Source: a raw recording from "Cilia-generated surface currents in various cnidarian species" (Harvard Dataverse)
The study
The authors filmed live cnidarians of many groups, including corals, anemones, zoanthids, octocorals and jellyfish, after applying a concentrated suspension of fluorescent beads to trace any water movement along the body surface. There are usually three specimens or colonies per species; no treatments or controls are recorded.

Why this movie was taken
It is one recording of this species in that survey. Zoanthids are colonial polyps, each with an oral disc fringed by tentacles. Beads are 63-75 µm and appear as bright dots, clumps or clouds, or as discs when out of focus. Cilia are not labelled and no tissue stain is recorded; tints depend on the red fluorescence lighting. When beads were applied and the animal's orientation are not recorded. It is a single magnified colour-camera view, about 13 µm/pixel (inferred), with 300 frames 0.1668 s apart, covering 0.0-49.9 s of an 86 s video, if 29.97 frames/s is real time. One frame in 5 is kept and dark margins are cropped. Beads can also move by sinking, leftover flow or the animal's own movements, and can stick in mucus; whole-view shifts and focus or brightness changes can come from the camera or operator.

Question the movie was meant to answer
Do beads move along the surface of this polyp, and if so, where, in which direction and how fast?

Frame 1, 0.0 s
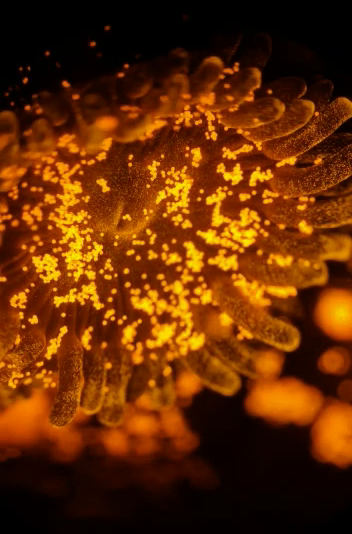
This is an expanded Zoanthus polyp facing us: a muscular oral disc with a slit-like mouth on a raised central mound, ringed by short, finger-like tentacles. Fine speckling in the tentacles is probably symbiotic algae or naturally fluorescent tissue granules, though no label identifies it. In anthozoans generally, ciliated epidermal cells beat in coordination over a thin mucus layer, driving water and trapped particles either toward the mouth for feeding or outward for cleaning, while the tentacles can also move food by bending. The beads, far larger than any cilium, will report the net result: whether the surface carries a load, along which paths and how fast.

The polyp is open and relaxed, with most tentacles extended outward and the mouth showing only as a narrow crease, so it has not closed up in response to the beads. Beads already lie across the disc, many in clumps and short chains, which suggests mucus is binding them, although they may simply have settled in aggregates. The mouth mound carries few, and many tentacle tips are nearly bare while beads sit between tentacle bases. That pattern could reflect outward clearing, or just sinking off high ground into grooves; one frame cannot show direction.

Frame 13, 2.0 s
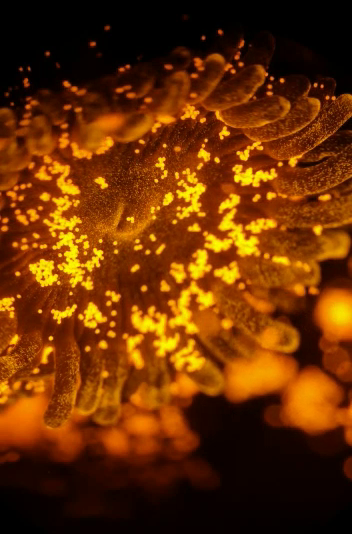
The oral disc is carrying beads outward, from around the mouth toward the tentacles, so the clearing suggested earlier now has direct support. The mouth keeps its place and its narrow crease while clumps move away on all sides, fastest on the open disc below the mouth, where single beads and small clumps head for the lower tentacles at roughly 0.2-0.25 mm/s (inferred scale); those bound for the right-hand tentacles make about 0.17 mm/s. The clumps on the mouth mound itself barely creep, and the zone beside the mouth thins. Many clumps keep their shape, probably because mucus or sticking binds them and cilia push them as rafts.

At the upper margin, several beads pass between tentacles and beyond their tips at about 0.2 mm/s, the quickest briefly near 0.4, so the fringe is no barrier to loose beads. Tentacles shift only slightly, too little to explain the disc-wide spread. Sliding down a domed disc could still contribute. A camera shift cannot explain it, because the mouth and the beads outside the upper left rim stay put. Out-of-focus aggregates outside the lower crown drift inward instead, at 0.2-0.3 mm/s, probably in separate water flow.

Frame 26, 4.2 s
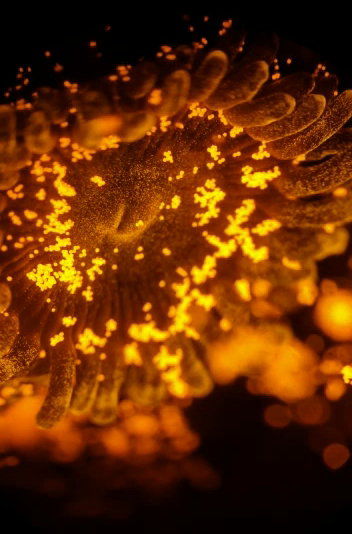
The oral disc keeps carrying beads outward, and the cleared zone around the mouth widens. Small clumps midway between the mouth and the right-hand tentacles travel at just under 0.2 mm/s (inferred scale), while others heading for the lower tentacles make 0.2-0.25 mm/s, so open-disc transport is fast in both directions. Clumps on the far left and beside the mouth mound barely advance. Nearby clumps also head for the upper margin, so simple sliding toward one side fits poorly, though drainage off a domed disc remains possible.

Clumps slow and crowd into an arc near the right and lower tentacle bases, where mucus probably helps hold them together. On one lower-right tentacle, beads round the tip and join a larger clump below it, suggesting the tentacle is an exit route. The right-hand tentacles hardly move, at about 0.02 mm/s, which may account for a little of the creep of clumps at their bases but not for the longer mid-disc travel. Defocused aggregates outside the crown still drift inward and now slide over a tentacle tip, separately from the disc's outward transport.

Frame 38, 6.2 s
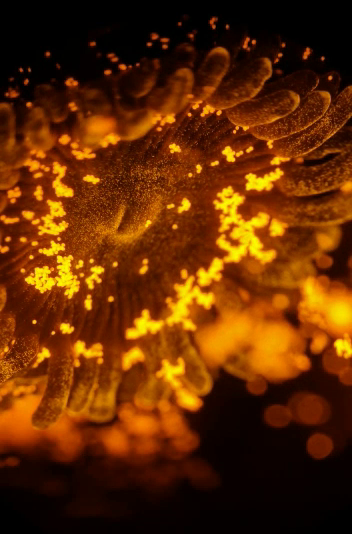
The disc's outward stream is feeding a growing jam at the tentacle bases. A clump midway to the right-hand tentacles crosses the open disc at about 0.14 mm/s (inferred scale) until it meets the branched clump ahead, which advances at only about 0.05 mm/s. Beads on the open lower disc still make about 0.2 mm/s. Their crowding suggests that cilia keep pushing rafts outward until the arc slows them, with mucus or sticking probably bridging the beads.

Part of the lower arc edges back toward the disc, but only in the last half-second and together with the tentacles beneath it, which change shape at that moment. The tentacles therefore probably pulled it; surface transport did not reverse. Another lower-right tentacle, meanwhile, carries a clump toward its tip at just under 0.1 mm/s, and the outer part breaks away past the tip, strengthening the case for an exit route, although sinking could help there.

Beads at the edge of the mouth mound also move away, at up to roughly 0.1 mm/s, while those on it creep several times more slowly, and none enters the mouth. Left-side clumps creep outward too, perhaps held back by heavy crowding or firmer sticking.

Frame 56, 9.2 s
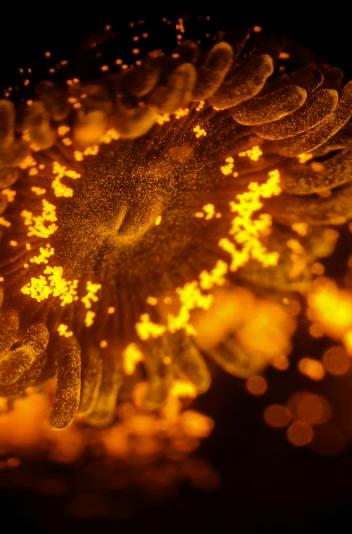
The disc has now cleared nearly all its central surface, and its outward transport works on every side, including the left. There a small clump crosses open disc at about 0.07 mm/s (inferred scale) and joins a stalled mass, so crowding or sticking probably slows the left-side clumps at least in part. Other clumps still head for the upper margin and right-hand tentacles at about 0.12-0.15 mm/s, and single beads on the lower disc at about 0.2, while one small clump beside the mouth creeps at only about 0.03 mm/s.

The tentacle fringe slows the load but also lets it through. Two right-hand clumps merge into a thicker arc, while another slips off between tentacles and blurs. On the lower-right tentacle the piece that broke away sinks into the out-of-focus heap beyond, and the rest of the clump reaches the tip. Cilia probably deliver beads to the edge, where sinking may finish the job.

In the last half-second, lower-left tentacles bend, probably by muscle contraction; most of the clearing came before this.

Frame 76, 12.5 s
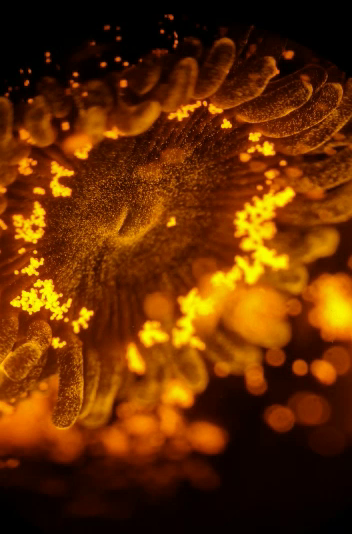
The disc has gone from emptying its centre to pushing its rim of beads outward. The last mid-disc clump on the right travels about 0.15 mm/s (inferred scale) and joins the arc, which itself advances roughly three times more slowly. The left masses, which I called stalled, also creep toward the tentacles at a similar 0.05-0.06 mm/s, and loose beads on the lower disc have gone. Jammed rafts therefore seem slowed by crowding or mucus rather than abandoned by the cilia.

Paths are not purely radial: two upper-right clumps turn as they travel, one slipping past its neighbour and the other skirting the tentacle bases, as uneven drag or local beat direction could cause. A small clump beside the mouth creeps down the flank of the mound, quickening from about 0.03 to 0.06 mm/s; nothing enters the closed mouth.

Meanwhile, defocused beads drift in over the right and lower disc margins, against the surface transport. They probably ride water above it, perhaps a return flow replacing what cilia expel, although leftover flow could do the same.

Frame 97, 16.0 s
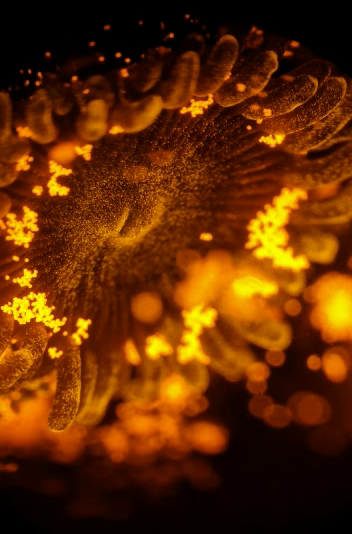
The rim jam is breaking up: the right-hand arc splits, and its lower piece travels outward and loses focus over the tentacle fringe, while the remaining arc keeps creeping outward at about 0.05 mm/s (inferred scale). The arc was probably several mucus-linked or merely touching rafts, pulled apart where one found an easier gap between tentacles. Left-hand rafts also edge farther out onto the tentacle bases.

The last clump beside the mouth leaves the mound and accelerates, from about 0.07 to nearly 0.2 mm/s, as it reaches open disc. Weaker drive or stronger adhesion on the mound could explain that, but so could a downhill slope. The mouth stays closed.

At the upper right, loose beads run sideways along the tentacle bases at about 0.2 mm/s and gather into a clump, as a mucus strand or local cross-current could produce; some then blur over the tentacles. Meanwhile, the defocused heap spreads inward over the lower-right disc, further separating the flow above from transport at the surface.

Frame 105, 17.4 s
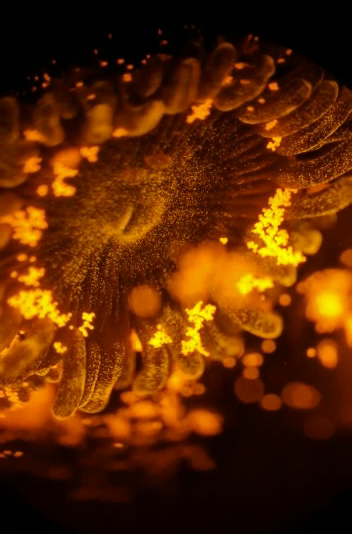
The disc is still clearing its last stray bead clump. Now well clear of the mouth mound, it crosses the bare surface toward the lower end of the right-hand arc at about 0.2 mm/s (inferred scale), so the faster transport on open disc is sustained. At the upper right, a tight cluster of about four beads moves outward over a tentacle at roughly 0.3 mm/s, faster than the disc rafts. Water flowing between and over the tentacles may carry it, since it is small and travels free of the rim rafts.

The big rim rafts make no clear progress. Their slight inward shift, shared by the tentacles and outer beads, comes from refocusing, which shrinks the whole view by about 5%, and does not mean the cilia have reversed. The lower tentacles and nearby rafts sharpen together, suggesting the beads rest on or just above the tentacle bases, while the heap stays blurred at another depth. The broken-off arc piece also sharpens in place, so its earlier blur did not show that it had left the fringe. The mouth remains closed.

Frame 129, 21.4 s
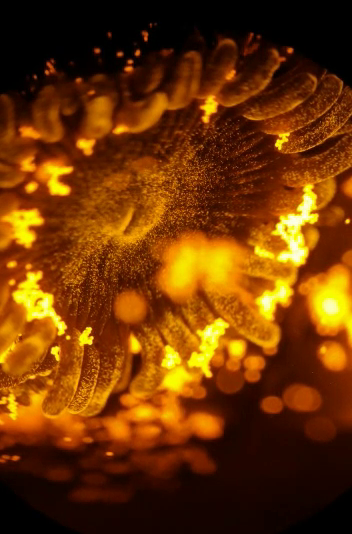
The polyp is now pushing its rim load off the disc and out along the tentacles. The right-hand arc, the broken-off piece below it and the lower rafts all advance at roughly 0.05-0.07 mm/s (inferred scale) once the spread caused by refocusing is allowed for. One lower raft travels along its tentacle until it covers the tip, while the broken-off piece moves outward beside the neighbouring tentacle. These rafts gain on the tentacles carrying them, whose tips end almost where they began. The pause at 17.4 s was therefore not a permanent jam. Tentacle cilia probably continue the disc's outward beat, though sinking or flow between tentacles could help at the tips.

The last stray clump reaches the arc and becomes part of its inward branch. Loose beads also leave the upper-right tentacles, while the left-hand rafts barely move. The defocused heap and disc-shaped bead hang almost still above the surface, so the inflow that brought them has faded here. The mouth stays closed over a bare centre; the brightening is a camera or lighting change, not added beads.

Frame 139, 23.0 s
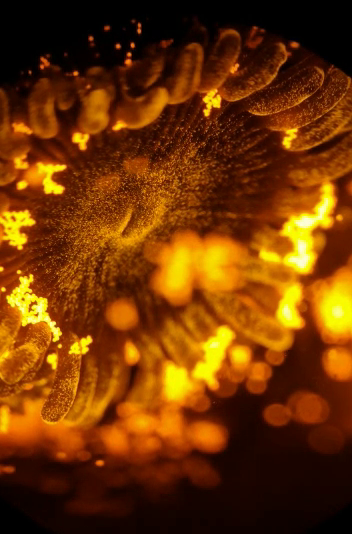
The polyp continues to discharge its rim load between and over the tentacles, though only part of the apparent movement is real transport. Refocusing spreads the whole crown slightly away from the mouth, and left-hand rafts and the upper-margin clump move about as much as the tissue beside them, so they show no clear progress.

Some right and lower rafts do outrun it. The outer end of the right-hand arc advances more than its inner end, leaving roughly 0.1 mm/s (inferred scale) after allowing for the spread, perhaps because beads at the gap between tentacles are free to move while mucus holds the rest. A small lower clump reaches its tentacle tip and merges, or at least overlaps, with the blurred clump below; the neighbouring raft also edges past the tips. Tentacle cilia probably bring them there, with sinking a possible help.

The disc stays bare and the mouth closed. The defocused heap shifts slightly inward again, but during refocusing this is weak evidence for return flow.

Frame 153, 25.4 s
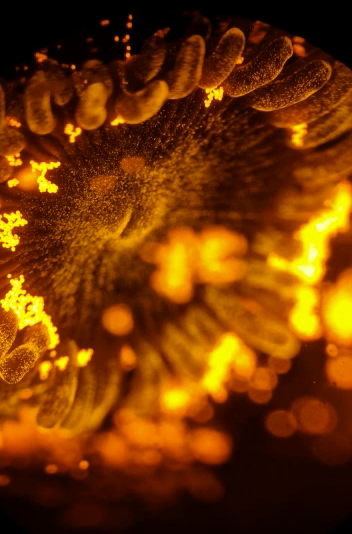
The polyp is still unloading its rim, slowly and unevenly. Refocusing again spreads the whole crown away from the mouth, so only movement relative to nearby tentacles counts. By that test, the outer end of the right-hand arc and the broken-off piece below it both gain on the tissue at roughly 0.05 mm/s (inferred scale), while the arc's inner end lags and the arc stretches. Its lower end comes to touch the broken-off piece, so the two rafts are closing up again at the fringe. Mucus or contact probably holds the inner beads while cilia, or water flowing between tentacles, draw the outer ones away.

At the lower left, a small clump pulls apart into separate groups while creeping outward along the tentacle bases. Weak binding and slightly different local drive could do this, though tentacle movement may help. A lower clump also slides past the tips toward the blurred heap, where sinking could contribute.

The large left-hand rafts and upper-margin clump show no clear progress beyond the tissue. The disc stays bare and the mouth closed, so there is still no sign of feeding transport.

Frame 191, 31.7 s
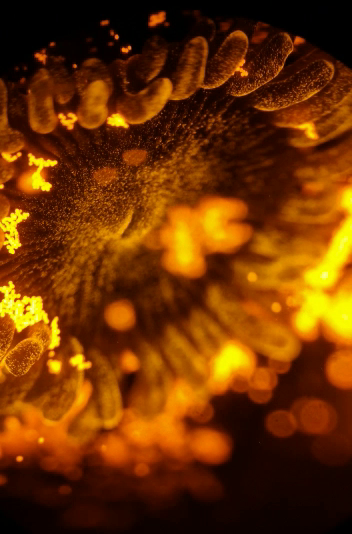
The polyp is now pushing rafts out through gaps between its tentacles. Mouth and nearby tentacles hold nearly still, so this is real transport: the upper-margin clump, which had shown no clear progress, leaves the disc edge and slips between two tentacles at about 0.08 mm/s on average, fastest at nearly 0.2 just before it lodges there (inferred scale). Tentacle cilia or water drawn through the gap could drive it. The right-hand arc keeps advancing, its inward branch shortening into it, and it now overlaps the broken-off piece below.

Small loose beads cross the right-hand fringe the other way, heading inward over the disc. The clearest slows from roughly 0.2 to 0.07 mm/s, strengthening the case for inward flow above the surface, whether replacement water or residual motion. The large defocused heap instead drifts across the disc toward the upper margin at about 0.06 mm/s, while two dim discs over the upper disc hold still, so this flow is neither uniform nor simply mouthward.

Lower-left tentacles shift position, probably by muscle contraction, and rearrange nearby clumps. The mouth stays closed.

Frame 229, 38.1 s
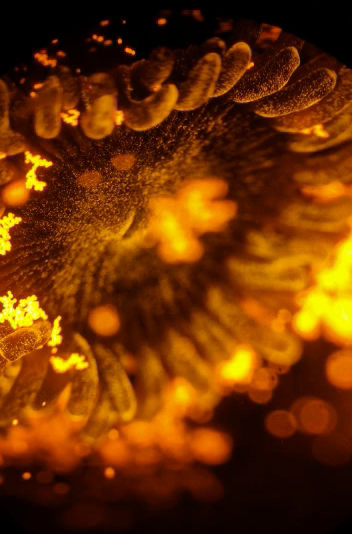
The polyp's surface water now shows both halves of a circulation: three loose beads that were drifting inward over the right-hand fringe stop, turn and head back out to the tentacles. They turn one after another, and the clearest pair then moves outward at about 0.1-0.15 mm/s (inferred scale), blurring as it goes. Probably they sank from the inflow above into the outward layer driven by surface cilia, though a local eddy would look similar.

Higher defocused material does not follow them. The heap drifts toward the upper left at about 0.04 mm/s, and the round bead and two dim discs creep leftward still more slowly, while the mouth stays put. That suggests a broad cross-flow, perhaps residual, rather than purely mouthward replacement.

The upper part of the right-hand arc still moves out, while its lower part barely shifts. Along the upper margin the tentacles, still a few seconds ago, begin to lean toward the mouth and speed up to about 0.03-0.05 mm/s, probably by muscle, partly covering the clump in their gap, so its fading is not all transport. Lower-left tentacles bend, and two neighbouring clumps meet. The centre stays clear and the mouth closed.

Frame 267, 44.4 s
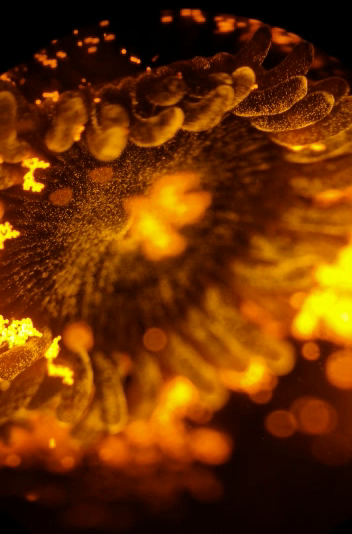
The polyp is now moving its own rim more than its load. Along the upper margin, the disc edge and tentacles move steadily toward the mouth at about 0.04-0.06 mm/s (inferred scale), fastest at the upper right, bringing more tentacles into view behind them. The mouth and several clumps outside the upper left rim hold nearly still, so this is body movement, probably muscle curling or tilting the rim. Lower-left tentacles and their rafts shift away from the mouth, so the polyp is not closing evenly.

The upper-margin clump rides inward with its tentacles and is partly hidden, while its neighbour disappears behind one. Neither shows outward transport, and the first has lost some of the ground gained by 31.7 s.

Above the disc, the heap drifts leftward at roughly 0.05 mm/s. The dim discs and round bead go slightly faster, about 0.06-0.07 mm/s, and slant away from the advancing rim, and a second round bead arrives over the lower disc. The heap now partly covers the mouth but remains blurred, so it is probably passing overhead rather than being fed inward. A broad cross-flow still fits best, though the tilting body could help drive it.

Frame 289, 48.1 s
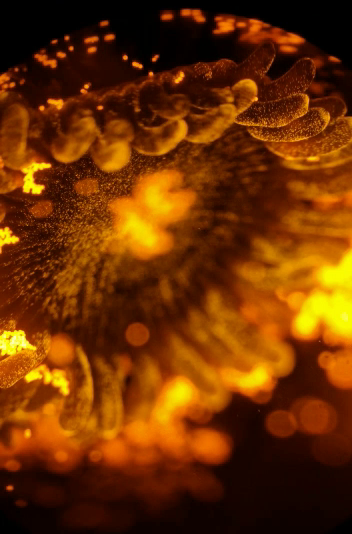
The polyp keeps folding its upper rim inward: tentacles there advance over the disc at about 0.04 mm/s, and those at the upper right at about 0.06 mm/s (inferred scale), probably by muscle. A small clump behind the rim stays put as the tentacles move off it and uncover it, while the upper-margin clump disappears behind its tentacle. Body movement, not surface transport, explains both changes. At the lower left, a bead chain swings outward between shifting tentacles, still linked, as mucus would allow.

Overhead, the heap still moves left at about 0.05 mm/s and the round beads at about 0.07, while the two dim discs keep slanting left and away from the advancing rim at 0.06-0.1 mm/s. The folding rim may be pushing water ahead of it on top of the cross-flow; sinking could contribute. One blurred bead beyond the right-hand fringe moves outward at about 0.06 mm/s, perhaps in the outflow.

The heap now hides the mouth, so its closure can no longer be checked, and the bare disc carries no tracers to show whether its cilia still beat outward.

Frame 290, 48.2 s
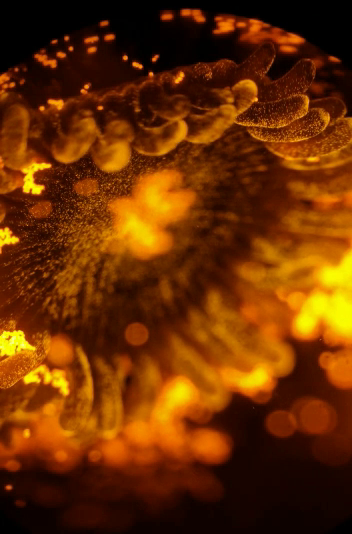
The polyp shows no resolvable change over this single frame step of about 0.17 s. At the rates already measured, the folding rim would advance less than one pixel (inferred scale) and the overhead material only about one. The upper tentacles, the left-hand rafts and the linked chain at the lower left accordingly look unchanged. The round bead over the lower disc and a few loose beads beyond the lower-left tentacles shift left by a pixel or two, which fits the continuing cross-flow but is too little to measure it.

The stillness does rule out a fast reaction here: the tentacles do not twitch or snap shut, so the inward folding is still probably a slow muscular movement. The heap still hides the mouth and the disc surface has no beads on it, so this step says nothing about whether the cilia are still beating outward.

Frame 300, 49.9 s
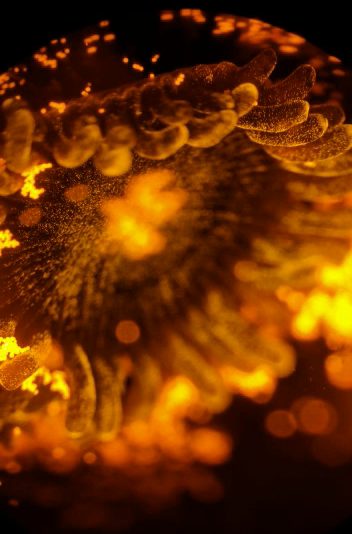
The polyp is still folding its upper rim slowly over the disc, at about 0.04 mm/s (inferred scale), slightly slower than before. The upper-right tentacle tips go a little faster, near 0.05 mm/s, while many beads outside the rim stay still, so this is the body moving, probably by steady muscle contraction. Beads lying along the rim ride in with it. The lower-left tentacles stretch or tilt outward instead, and one shifts against the raft it carried, so folding remains local.

Water overhead keeps crossing leftward. It carries the heap at roughly 0.05 mm/s and the round bead and loose beads beyond the lower-left crown at about 0.07, and a blurred bead moves inward over the right-hand fringe. This wider reach favours broad flow over a purely mouthward return current. The two dim discs go only slightly faster, about 0.08 mm/s, but angle away from the rim, so any extra water pushed by the fold is a small addition.

The heap keeps its shape as it passes, with no sign of ingestion. No clear outward raft transport shows now, and with the disc bare, ciliary beating there remains untested.

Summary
The open *Zoanthus* polyp behaves as a self-clearing surface. Its cilia probably drive bead clumps, perhaps bound by mucus, away from the mouth, and its tentacle fringe slows and then releases them. At 0.0 s beads lie across the oral disc. By 9.2 s the centre is nearly bare, with beads and clumps on open disc having moved outward on all sides at about 0.1-0.25 mm/s (inferred scale), fastest below the mouth. They crowd into arcs at the tentacle bases that creep at about 0.05 mm/s. From 16 to 32 s the arcs split, and rafts creep out along tentacles or through gaps, mostly at 0.05-0.1 mm/s on the right, lower and upper sides, while left-hand rafts lag. No bead was seen entering the mouth while it was visible. Above the disc, blurred aggregates first drift inward over the right and lower margins at up to 0.3 mm/s, then nearly stop, and from about 32 s mostly cross leftward at 0.03-0.1 mm/s. From about 33 s the upper rim begins to lean inward and then folds steadily at about 0.04-0.06 mm/s, probably by muscle, while lower-left tentacles shift outward. Outward raft transport is no longer clear by the end.

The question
Yes: beads move along the oral disc, outward from the mouth toward and between the tentacles. Beads and clumps on open disc travel at roughly 0.12-0.25 mm/s, those at the edge of the mouth mound at 0.1 mm/s or less and on it far slower, and rim rafts at about 0.05-0.1 mm/s (inferred scale and real-time playback). The movie answers where and which way clearly, but speed and cause only partly. The best evidence is 0.0-9.2 s, when the centre clears around a steady mouth, and 9.2-21.4 s, when the rim load moves onto the tentacles. Excerpts of specimens #1 and #2 likewise show beads leaving the disc for the tentacles. Cilia are the likely cause, but sliding off a domed disc or leftover flow could contribute. After that, refocusing, body movement and the lack of disc beads limit the test.

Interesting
1. The last clump by the mouth creeps at 0.02-0.06 mm/s on the mound, then speeds up from 0.07 to about 0.2 mm/s on leaving it (9-17 s). Ciliary drive may be weaker, or adhesion stronger, near the mouth; a slope could do the same. Confidence is high in the speeding up but low in its cause, from one clump. Test: track small single beads at matched slopes, with the polyp tilted and with cilia arrested.

2. Loose beads drift inward above the right-hand fringe, then turn outward (28-38 s). Surface outflow may draw replacement water from above. The turn is fairly certain, but the cause is not, since the heap crosses instead. Test: side-view particle tracking in still water, with cilia active and arrested.

3. The upper rim folds slowly while lower-left tentacles move outward (33-49.9 s). Muscle control may be local, perhaps responding to particle load or light. Confidence in the movement is high, in any trigger low. Test: film longer with no beads, local beads and altered light, checking whether clearing continues.

